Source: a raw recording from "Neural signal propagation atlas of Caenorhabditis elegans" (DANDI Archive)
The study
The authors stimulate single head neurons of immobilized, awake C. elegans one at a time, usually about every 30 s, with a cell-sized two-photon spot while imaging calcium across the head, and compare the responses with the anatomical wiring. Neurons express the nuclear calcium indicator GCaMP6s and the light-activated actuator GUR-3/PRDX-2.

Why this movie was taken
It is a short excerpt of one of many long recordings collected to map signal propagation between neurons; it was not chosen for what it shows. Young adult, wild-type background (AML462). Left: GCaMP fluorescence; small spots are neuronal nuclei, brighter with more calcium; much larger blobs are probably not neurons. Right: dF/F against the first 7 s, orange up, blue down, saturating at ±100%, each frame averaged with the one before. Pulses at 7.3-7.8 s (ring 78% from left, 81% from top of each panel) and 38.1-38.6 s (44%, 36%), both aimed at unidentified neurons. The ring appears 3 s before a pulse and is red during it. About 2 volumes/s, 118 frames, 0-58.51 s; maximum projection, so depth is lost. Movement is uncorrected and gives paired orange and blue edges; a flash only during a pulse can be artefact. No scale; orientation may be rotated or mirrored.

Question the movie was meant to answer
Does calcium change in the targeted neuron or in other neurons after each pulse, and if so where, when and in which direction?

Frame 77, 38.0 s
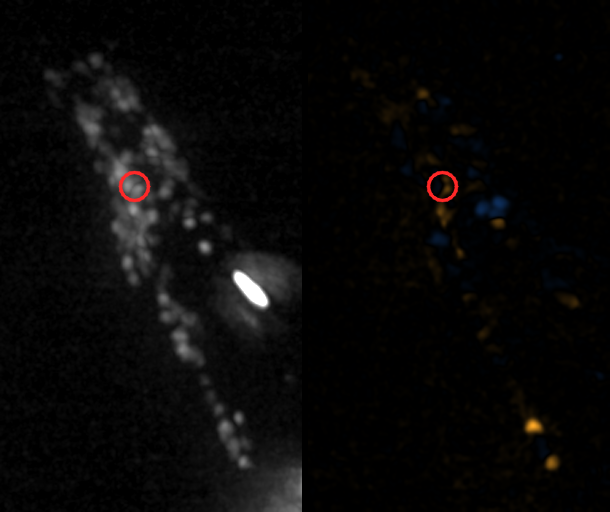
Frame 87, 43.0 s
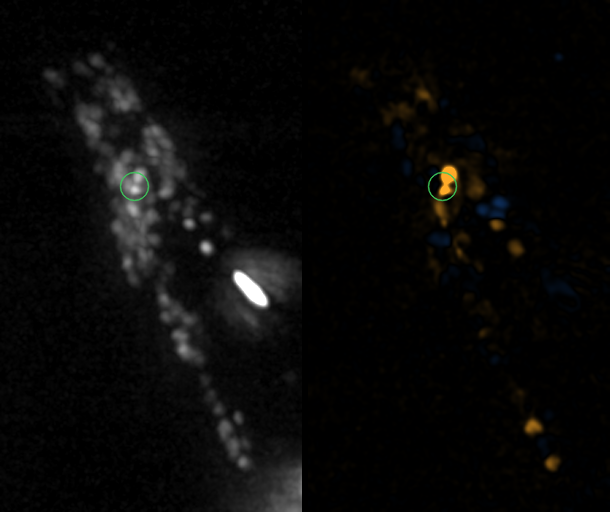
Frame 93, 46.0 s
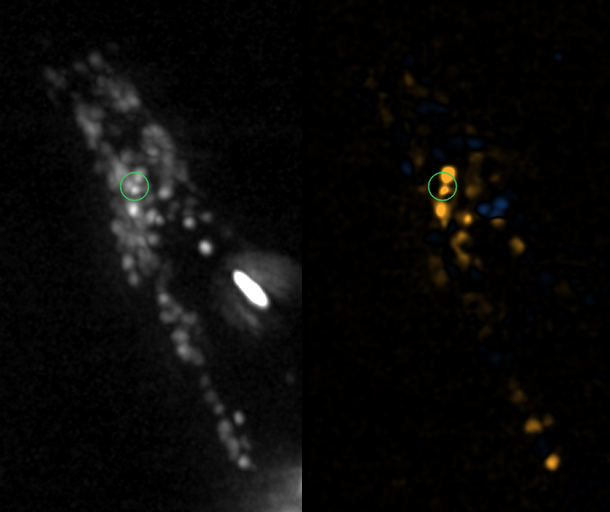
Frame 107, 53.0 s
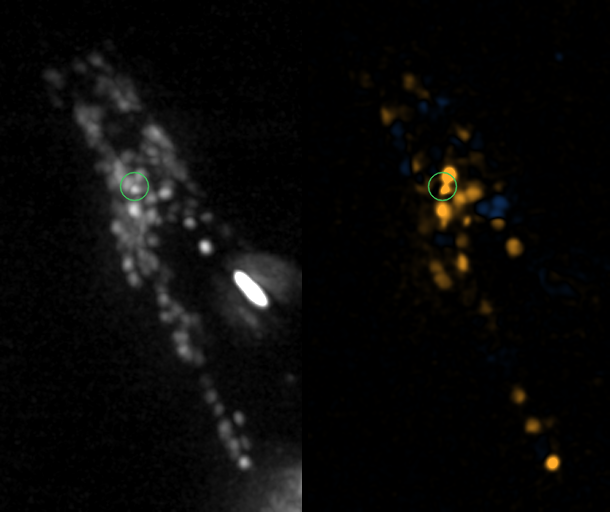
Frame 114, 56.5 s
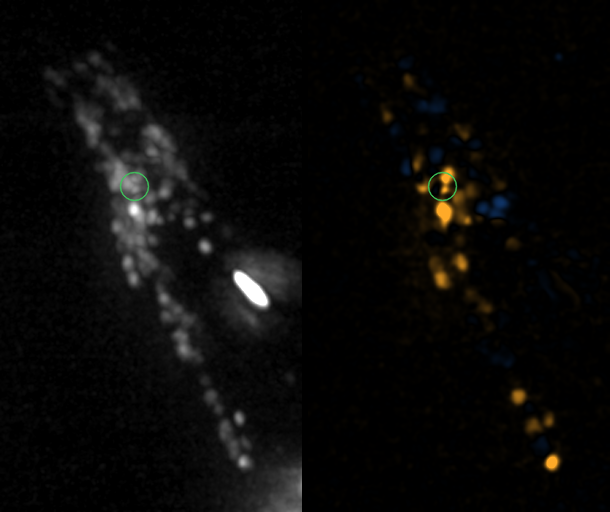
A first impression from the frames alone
Ordered, delayed ignition beginning beside the target rather than at its centre. Seen: the light-locked brightening has vanished by 39 s; the edge nucleus starts at 40-40.5 s, the one inside the ring about a second later, and the one just behind climbs at 43-46 s and becomes brightest while the edge neuron relaxes. Inference: slow depolarization reaching a threshold, followed by recruitment through synapses, gap junctions or peptides, would explain a silent interval and an ordered sequence. Unequal direct illumination or an upswing of already active neurons could produce the same order.

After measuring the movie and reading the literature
Delayed calcium rise in two touching neurons
In one trial, a worm neuron hit by a half-second laser pulse stayed dark for about two seconds and then brightened along with a neighbour that was slightly ahead; the delay is common but not universal in this dataset, and what causes the order cannot be told.

First, what cannot be tested: this target was stimulated once in the material given, its cells are unidentified and depth is lost. No test of threshold, synapse, gap junction or peptide was possible, so the reader's mechanism is neither supported nor refuted.

What is seen. The light flash falls on one nucleus, I, about 3 px from the ring centre. It is gone by 39.0 s, I stays near baseline until 40.0 s, and then climbs about threefold. The edge nucleus E climbs with it. By half-rise E leads I by about 0.5-0.9 s, but by a uniform onset rule the two tie at 3.0 s after the pulse, and the part of E inside the ring barely leads. P, behind, reaches half-rise at 44.5 s and peaks at 56.5 s while E relaxes. The silence and the late P are confirmed; the E-then-I order is only partly confirmed. 'Rather than at its centre' is misleading, because the hit nucleus itself responds.

Could the processing have produced it? Motion and clipping are excluded. Projection over a 0.5-s sweep could produce part or all of the short E-I lead, and could hide light reaching E at another depth. The right panel averages each frame with the one before, which blurs onset; these measurements use the left panel. The excerpt leaves out repeats.

Is it linked to the pulse? Large rises occur in 2 of 50 nuclei after this pulse and in 0 of 300 pulse-free nucleus-windows of the clip; across six movies, 6 of 706 against 2 of 2118. That supports pulse-locking of E and I, with non-independent nuclei and an event picked beforehand. Against it, E had crept up from 27 s, and P had already risen twice before the pulse; P is about as likely to be continuing activity as recruitment.

Does it repeat? Of six other flash-marked, responding, unclipped nuclei, four show a silent gap and two do not. The delay is therefore frequent, not universal, and is seen in three of five other movies. A neighbour precedes the hit nucleus in two of these six, both in one worm. Slow actuator and indicator kinetics are the simplest account of the gap (inference), but the two fast events mean it is not a fixed delay.

Other causes of E's rise stay open. Direct light on E is not favoured: it brightened by 3.5 at most, against 30 in I and 5.9 of scatter, though E was dim.

Literature. The source paper measures such responses, reports that downstream responses vary, and says most close neighbours do not respond. What is left as new is one unidentified trial, of low interest without repeats.

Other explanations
(a) Partial direct illumination of E. For: 14 px away, bodies probably touching; E not later than I. Against: E +3.5 in frame 78 and -0.8 in frame 77, against I +29.6 and +15.8, with scatter background +5.9 in frame 78. E's dimness weakens this test and depth is lost. About 0.2.
(b) Upswing of already active cells. For: E and P rose before the pulse; looser detector finds 0-3 of 50 onsets without a pulse in this movie. Against: 0 of 300 pulse-free nucleus-windows here hold a rise as large as E and I. About 0.15 for E and I; about 0.5 for P.
(c) Sampling skew produces the E-I order. Each frame projects a sweep lasting about 0.5 s and depths are unknown, so up to about 0.5 s of a 0-0.9 s lead may be skew. Even/odd frames show no systematic difference, so its direction is unknown. About 0.5 that it matters.
(d) Threshold ignition and ordered recruitment. No test in these files; several hit nuclei elsewhere ramp gradually (plots). About 0.1.
(e) Motion or clipping: excluded for E and I.

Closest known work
Nearest: PMC10632145 (opened). Same dataset, same evoked autoresponse and downstream response; differs in averaging identified pairs, and no target led by its neighbour was found in the passages read. Left as new: only this single, unidentified instance.
PMC11228852 (TWISP, opened): GUR-3-dependent transients have rise and fall times similar to odour responses, and soma light suffices; no onset delay or neighbour order in the passages read.
PMC9521893 (opened): H2O2 and light responses via GUR-3, LITE-1 and PRDX-2 in I2 and PHA; no comparable delay in the passages read.
PMC6401061 (not opened; abstract): all-or-none depolarisation in ASEL by patch clamp, a precedent for a threshold in another cell.

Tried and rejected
Phase correlation returned exact zeros in y and was replaced by a gradient fit. Alternating up/down sweeps were suspected from E's step-like rise; no even/odd difference was found. The ring is not proof of aim: in main pulse 1 the flash is 20 px left of it, so flash-marked nuclei are used. My first draft counted delays in 8 of 10 events and all 5 movies; a uniform rerun gave 4 of 6 events in 3 of 5 movies, and neighbour-first in 1 movie rather than 2. The looser detector gave 48 onsets in 12 pulse windows against 20 in 24 pulse-free ones; pulse-free windows lie 10-25 s after a pulse, so they may contain late evoked rises and are not perfectly free. other5 frames alternate in brightness and were corrected by parity.

